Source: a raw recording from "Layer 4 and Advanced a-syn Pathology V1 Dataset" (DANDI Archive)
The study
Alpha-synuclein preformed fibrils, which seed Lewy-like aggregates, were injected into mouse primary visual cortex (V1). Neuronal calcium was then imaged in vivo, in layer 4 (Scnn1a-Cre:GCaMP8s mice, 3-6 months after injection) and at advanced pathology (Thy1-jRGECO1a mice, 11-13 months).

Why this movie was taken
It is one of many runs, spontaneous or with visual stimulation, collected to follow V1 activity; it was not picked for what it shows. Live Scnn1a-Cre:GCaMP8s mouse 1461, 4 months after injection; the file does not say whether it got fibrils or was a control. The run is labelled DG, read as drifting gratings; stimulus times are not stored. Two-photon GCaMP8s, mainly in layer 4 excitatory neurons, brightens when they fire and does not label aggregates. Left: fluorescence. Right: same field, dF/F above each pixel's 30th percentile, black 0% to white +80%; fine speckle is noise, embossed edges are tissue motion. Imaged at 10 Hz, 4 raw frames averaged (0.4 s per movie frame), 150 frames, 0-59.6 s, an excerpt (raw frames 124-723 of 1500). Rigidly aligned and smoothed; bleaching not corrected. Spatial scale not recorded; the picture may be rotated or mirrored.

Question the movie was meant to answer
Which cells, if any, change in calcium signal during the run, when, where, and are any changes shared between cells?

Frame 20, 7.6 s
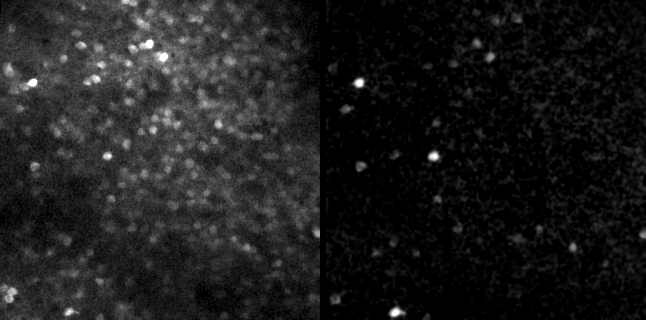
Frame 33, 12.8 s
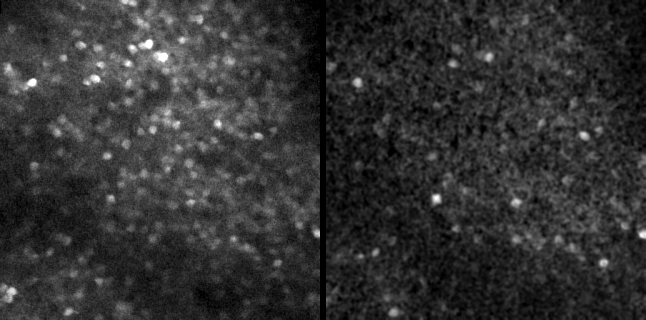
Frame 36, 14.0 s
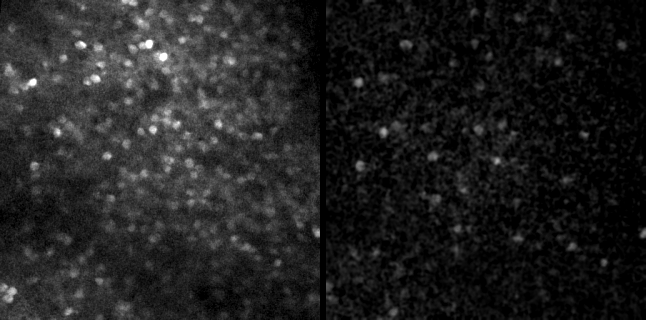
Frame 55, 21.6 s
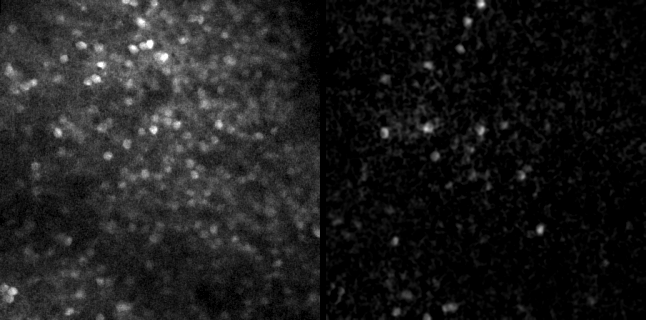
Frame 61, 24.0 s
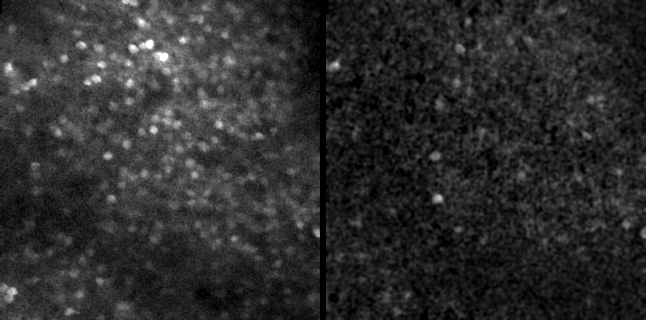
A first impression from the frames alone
The 4 s rhythm appears to contain two roughly antiphase classes of neuron. Seen: taking time modulo 4 s, the left cell peaks near phase 2 (10.0, 14.0, 17.6, 22.0, 50.0, 54.0, 58.0 s), as does the top cell (42.0 and 46.4 s; 38.8 s is later). Others cluster near phase 0-1: the below-left cell at 4.8, 8.4, 12.8, 24-25 and 28.8 s, and the upper cell at 20.4, 24.4, 32.0, 40.8, 44.0 and 52.4 s. Inference: if each cycle pairs a grating with a blank, one class may respond to grating onset and the other to its offset or the blank. The notes attribute the turnover to direction tuning, which explains skipped beats but not opposite phases within a beat.

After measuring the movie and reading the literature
Early and late visual neurons, possibly on/off
During a movie thought to show moving stripes every four seconds, most rhythm-following visual-cortex neurons brightened in one part of each cycle while a smaller number reliably brightened just as the others faded, as cells preferring the stripes switching on or off would do, though two sharply separate groups were not proven.

What cannot be shown comes first. Stimulus times are not stored, so aligning cells to grating onset and offset, the decisive test, cannot be run. And a test for more than one phase mode does not reject a single skewed distribution in any of four grating movies (main p=0.12 at best). The reader's 'two classes' is therefore narrowed to 'early and late cells that keep their timing'.

That narrower claim is solid. The 4 s rhythm is the top whole-field frequency in four of four grating-labelled movies and neither of two spontaneous ones. In the main movie 63 of 148 active cells follow it, against 2 of 147 and 3 of 84 in spontaneous movies. All six cells the reader named have the phase described, three late and three early, each steady to within 0.35 s between halves, although several individual peaks fall off the pattern. When cells are sorted in one half and tested in the other, 76 of 84 early and 28 of 34 late assignments hold, where shuffled labels give 10.5 late. Averaged, 15 late cells rise as 39 early cells fall. The shift is about 120 degrees, so 'successive' fits better than 'antiphase'.

The difference repeats in rec_16239003 (late 42 of 49 kept) and, on few cells, rec_16239105 (11 of 13); it is unconvincing in rec_16238830.

Could processing have made it? Rigid alignment and four-frame averaging applied to every movie, and spontaneous movies lack the rhythm. In-plane motion has no such component. Neuropil subtraction sharpens the separation: without it the late mode is a shoulder, though late cells stay late (24 of 26). The excerpt holds fifteen cycles, 600 of 1,500 raw frames. Folding cells chosen by phase is circular, so the held-out test carries the weight.

The likeliest cause, about 60%, is a grating followed by a blank, with a minority of cells preferring offset or blank. Late folds are peaks rather than dips in 17 of 17 cells, which favours this over simple suppression. Static-then-drifting gratings, or a continuous spread of delay across visual space, remain open; in the main movie same-group cells are neighbours (p=0.0005), but not clearly elsewhere. Direction tuning explains skipped beats, not phase, so the first reader's argument on that point stands.

No source paper was found. The nearest paper opened, PMC9072422, maps ON and OFF domains in mouse V1 with other stimuli. Little is left as new, and nothing here bears on alpha-synuclein, because treatment is not recorded.

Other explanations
1. Other paired epochs, for example static then drifting grating: same two windows; not excluded; about 15%.

2. One continuous, skewed spread of response phase (retinotopic or aperture delay, or drift phase). One mode is not rejected. Same-group cells are neighbours in the main movie (30-70 px: 0.70 vs 0.57 shuffled, p=0.0005) but not clearly in rec_16239003 (p=0.06) or rec_16239105 (p=0.20). Against: the abrupt late rise as early cells fall. About 15%.

3. Cells suppressed by gratings and recovering in the blank: predicts dips; late folds are mostly peaks, but the high-passed fold has no blank baseline and 7 of 30 late cells in rec_16239003 look dip-like. About 5-8%.

4. Direction tuning alone: explains skipped beats, not a phase kept across halves; rejected as the cause of phase. Direction order could not be recovered.

5. Neuropil over-subtraction: predicts late phase near 2.8 s; observed 1.96 s, and late cells stay late and stable at weight 0 (24/26). Rejected for stability; it does sharpen the apparent separation.

6. Motion: no 0.25 Hz component in frame shifts, <=0.015 px in the main movie. Axial motion untested.

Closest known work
Nearest opened: PMC9072422 (passages): ON and OFF neurons form spatial domains in mouse V1, about 25% of data from layer 4. Same: two response kinds, clustering. Differs: contrast sign mapped with sparse noise, not timing within a grating cycle.

PMC4537103 (passages): in V1 a grating flash gives a late response, preferentially in the cells activated early; it mentions the 'well-known OFF response'. Differs: short flashes, same cells early and late.

PMC7092962 (passages): about 90% of layer 4 cells respond to drifting gratings; no offset group in passages read.

PMC6971207 (passages): Scnn1a layer 4 imaging, 3 s gratings, 5 s gray; no offset group in passages read.

PMC11039481 (passages): discusses Off-receptive-field latency; a different question.

PMC5519560 (searched within): neuropil responses to gratings; no offset group found.

Left as new: only the fraction and within-run stability of late cells among Scnn1a GCaMP8s neurons in these movies. ON and OFF responses in V1 are established knowledge.

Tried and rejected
Silverman one-mode test: not rejected in any DG movie, so the claim of two discrete classes was withdrawn.

Pooled rise-event bimodality: not significant in the main movie. In rec_16238830 R2 was significant, but so it was in one spontaneous movie (p=0.008), so this test is not specific.

Beat-to-beat similarity for direction order: only lag 1 slightly positive (0.08-0.20); no repeat found.

Half-to-half agreement after whole-run selection: biased (spontaneous cells also gave 0.85); replaced by held-out halves with shuffled labels.

Clustering: weak or absent outside the main movie.

Not possible: full 1,500-frame run, stimulus alignment, same cells in another run.

